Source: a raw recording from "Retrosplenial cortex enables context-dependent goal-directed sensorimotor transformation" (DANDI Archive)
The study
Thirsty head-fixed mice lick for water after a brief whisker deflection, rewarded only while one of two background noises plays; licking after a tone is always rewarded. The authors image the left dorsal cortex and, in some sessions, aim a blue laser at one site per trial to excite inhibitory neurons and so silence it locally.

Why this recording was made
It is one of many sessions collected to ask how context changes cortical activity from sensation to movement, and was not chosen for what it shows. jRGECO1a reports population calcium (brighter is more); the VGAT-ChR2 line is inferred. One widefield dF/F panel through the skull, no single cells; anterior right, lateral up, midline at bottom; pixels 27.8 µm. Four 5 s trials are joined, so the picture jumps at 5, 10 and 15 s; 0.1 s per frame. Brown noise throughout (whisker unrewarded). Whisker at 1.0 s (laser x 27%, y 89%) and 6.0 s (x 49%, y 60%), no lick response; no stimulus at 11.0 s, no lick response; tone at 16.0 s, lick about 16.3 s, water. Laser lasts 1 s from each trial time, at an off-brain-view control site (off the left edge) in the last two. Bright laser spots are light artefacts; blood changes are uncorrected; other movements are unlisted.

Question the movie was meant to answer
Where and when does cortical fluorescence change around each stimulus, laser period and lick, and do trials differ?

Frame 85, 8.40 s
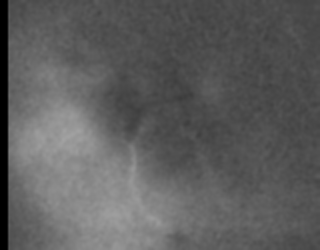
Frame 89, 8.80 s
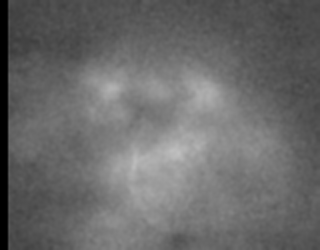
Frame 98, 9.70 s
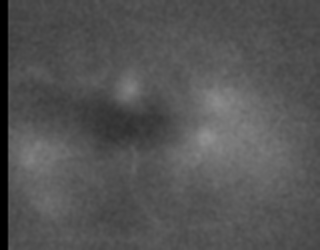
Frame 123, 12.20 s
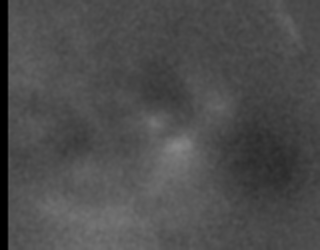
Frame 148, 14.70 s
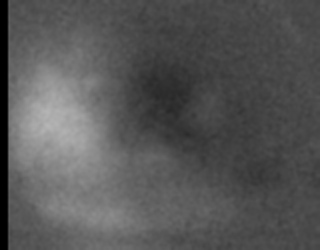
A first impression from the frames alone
Posterior cortex falls with off-view control light and no stimulus, then recovers at light offset. Seen: posterior cortex is low by 11.30 s and still low at 11.90 s, while lateral and frontal cortex is active; the low has largely lifted by 12.20 s. The notes place onset at 11.10 s, one frame after the light starts. No whisker or tone is given. Inference: scattered light reaching ChR2, the mouse seeing the flash, or chance timing. If real, the off-target control is not neutral for posterior areas, which matters for comparisons that use it as baseline. Brief posterior falls also occur without light, so one trial is weak evidence.

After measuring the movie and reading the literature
Off-brain control laser dims nearby posterior cortex
With the blue laser parked just outside the imaged brain as a "do nothing" control, the nearest, posterior cortex dimmed in 7 of 7 trials from two mice, but only 4 of the 7 (including all 3 without any stimulus) showed both a sharp drop at light-on and a recovery at light-off, and the cause is untested.

What is missing first: no ChR2-negative jRGECO1a mouse under the off-brain spot, no shielded light and no average over whole sessions was available. The cause is therefore untested.

What is seen: in trial three no whisker or tone is given and the laser is parked just off the posterior edge of the picture. Posterior cortex, probably visual, drops from about 3% to below zero by 0.1 s, reaches about -2.7% and recovers from 0.2 s after light-off, overshooting to almost 5%. Lateral and frontal cortex stay bright for most of this time. The first reader's observation is confirmed, and so is the caution: 6.9% of laser-free windows starting at the same level fall as far.

Other movies strengthen it, within limits. Posterior cortex falls in 7 of 7 control-site trials from two mice, by 2.8% on average. The result survives matching for pre-laser level (p = 0.0002) and removal of the reported trial (p = 0.0006). Only 4 of 7 show both a drop at light-on and a recovery at light-off: this trial and all three in rec_16214006. These include all three no-stimulus trials. The other three contain tones, whisker deflections and licks; one shows no recovery at all. In the reported mouse, only this trial has the full pattern.

The best clue to cause is laser position. Four of four on-brain spots within about 1.7 mm dim posterior cortex; five of five beyond about 2 mm go with a rise, though two of those contain licks. If the mouse merely saw the light, a fall for near and a rise for far spots would be odd, and seen laser light excites visual cortex in opsin-free mice. A calcium-insensitive mouse mostly shows a slight rise. Light reaching ChR2-bearing inhibitory neurons fits best, about 65%; a visual response to this particular spot is the main rival, about 18%. Genotype and spot position are inferred or unknown.

Fixed background subtraction and frame averaging cannot create the effect, and trial joins fall a second before the laser. The short excerpts may be unrepresentative.

The nearest known work is Li et al. 2019: inhibition in this mouse line spreads beyond the spot and rebounds. What remains new is only that an intended off-brain control coincides with dimming of adjacent cortex here. The source paper uses these trials as baseline for behaviour and cortical trajectories; in the passages read I found no report of it. Posterior comparisons could be biased towards no effect, but this was not tested. Retrosplenial cortex falls in only 3 of 7 trials, so nothing here overturns that claim.

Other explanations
1. The mouse sees the laser (about 18%). Untested directly. For: the light is visible; laser light drives visual cortex through the retina in opsin-free mice in darkness. Against: that effect is an increase, and 5 of 5 far spots go with a rise. A negative response peculiar to this spot's position relative to the eye is not excluded; the far-spot rise may be visual or network disinhibition.

2. Brain state or chance (about 10%). For: similar dips without light; high pre-laser level predicts a fall (null slope -0.73); 5 of 7 trials are individually unremarkable once level-matched (p 0.07-0.31). Against: pooled level-matched p = 0.0002, and p = 0.0006 without the reported trial.

3. Optical artefact of blue light on jRGECO1a (about 5%). Against: on-brain spots are bright, not dark; tdTomato control trials mostly rise slightly. Indicator differs, so not decisive.

4. Blood volume or movement (about 2%). Against: falls within 0.1-0.2 s and equally fast recovery are too quick for blood (established knowledge). Movement not measured beyond corner flicker.

5. Task stimulus or licking: cannot explain the 3 no-stimulus, no-lick trials; can distort the other 4 (2 tone, 2 whisker; 3 with licks).

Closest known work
Nearest: PMC6892606 (opened; Li et al. 2019). Same: VGAT-ChR2 inhibition spreading well beyond the blue spot, rebound after offset. Differs: spots on cortex, electrophysiology. Left as new: only that a spot intended as off-brain control coincides with dimming of the adjacent imaged cortex in this dataset (7 of 7 trials, 4 with the full pattern).
PMC13707375 (opened; Zapit): warns of off-target behavioural effects by scatter in VGAT-ChR2 mice; no off-brain-control imaging found.
PMC11543908 (opened): laser light excites visual cortex via the retina; opposite sign.
PMC12369306 (opened): rebound in V1, anaesthetised, on-target light.
PMC8324299 (opened): inactivation mapping compared with non-laser trials.
PMC4686123 (not opened; abstract): retinal activation by optogenetic light alters behaviour.
PMC13313688 (opened): the source; uses the control as baseline.

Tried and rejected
Could processing have made it? Subtracting each pixel's 25th percentile is constant in time and cannot create a time change. Averaging 5 raw frames blurs timing to 0.1 s. Joining trials puts jumps at 5, 10 and 15 s, 1 s before each laser, not at its onset or offset. Four-trial excerpts could be an unrepresentative sample; this cannot be checked here. Single-panel widefield signal mixes depths and blood. Interaction of 50 Hz pulses with the 50 Hz camera was not testable, but would be expected to brighten rather than darken (inference). Clipping: none in the main movie; in rec_16214006 several no-stimulus laser frames clip at black in the ROI, so those falls are lower bounds.

Measurements against: at other ROIs falls number 7 of 7 (8,50 and 12,40), 6 of 7 (18,50 and 12,65), 4 of 7 posteromedial (22,75), 3 of 7 retrosplenial, 1 of 7 S1. So "posterior-medial" is not supported as a general effect. In the main trial S1 also fell by 2.2. Control versus all on-brain spots pooled: p = 0.057, since near spots also dim it. Tone trials alone p = 0.10; whisker trials have no significant rebound (p = 0.37); PB188 rebound p = 0.10. rec_16214013's trial was already falling before the light; the first rec_16214006 trial began while activity was falling elsewhere. The all-trial distance correlation assumed a control position; the on-brain-only one does not.

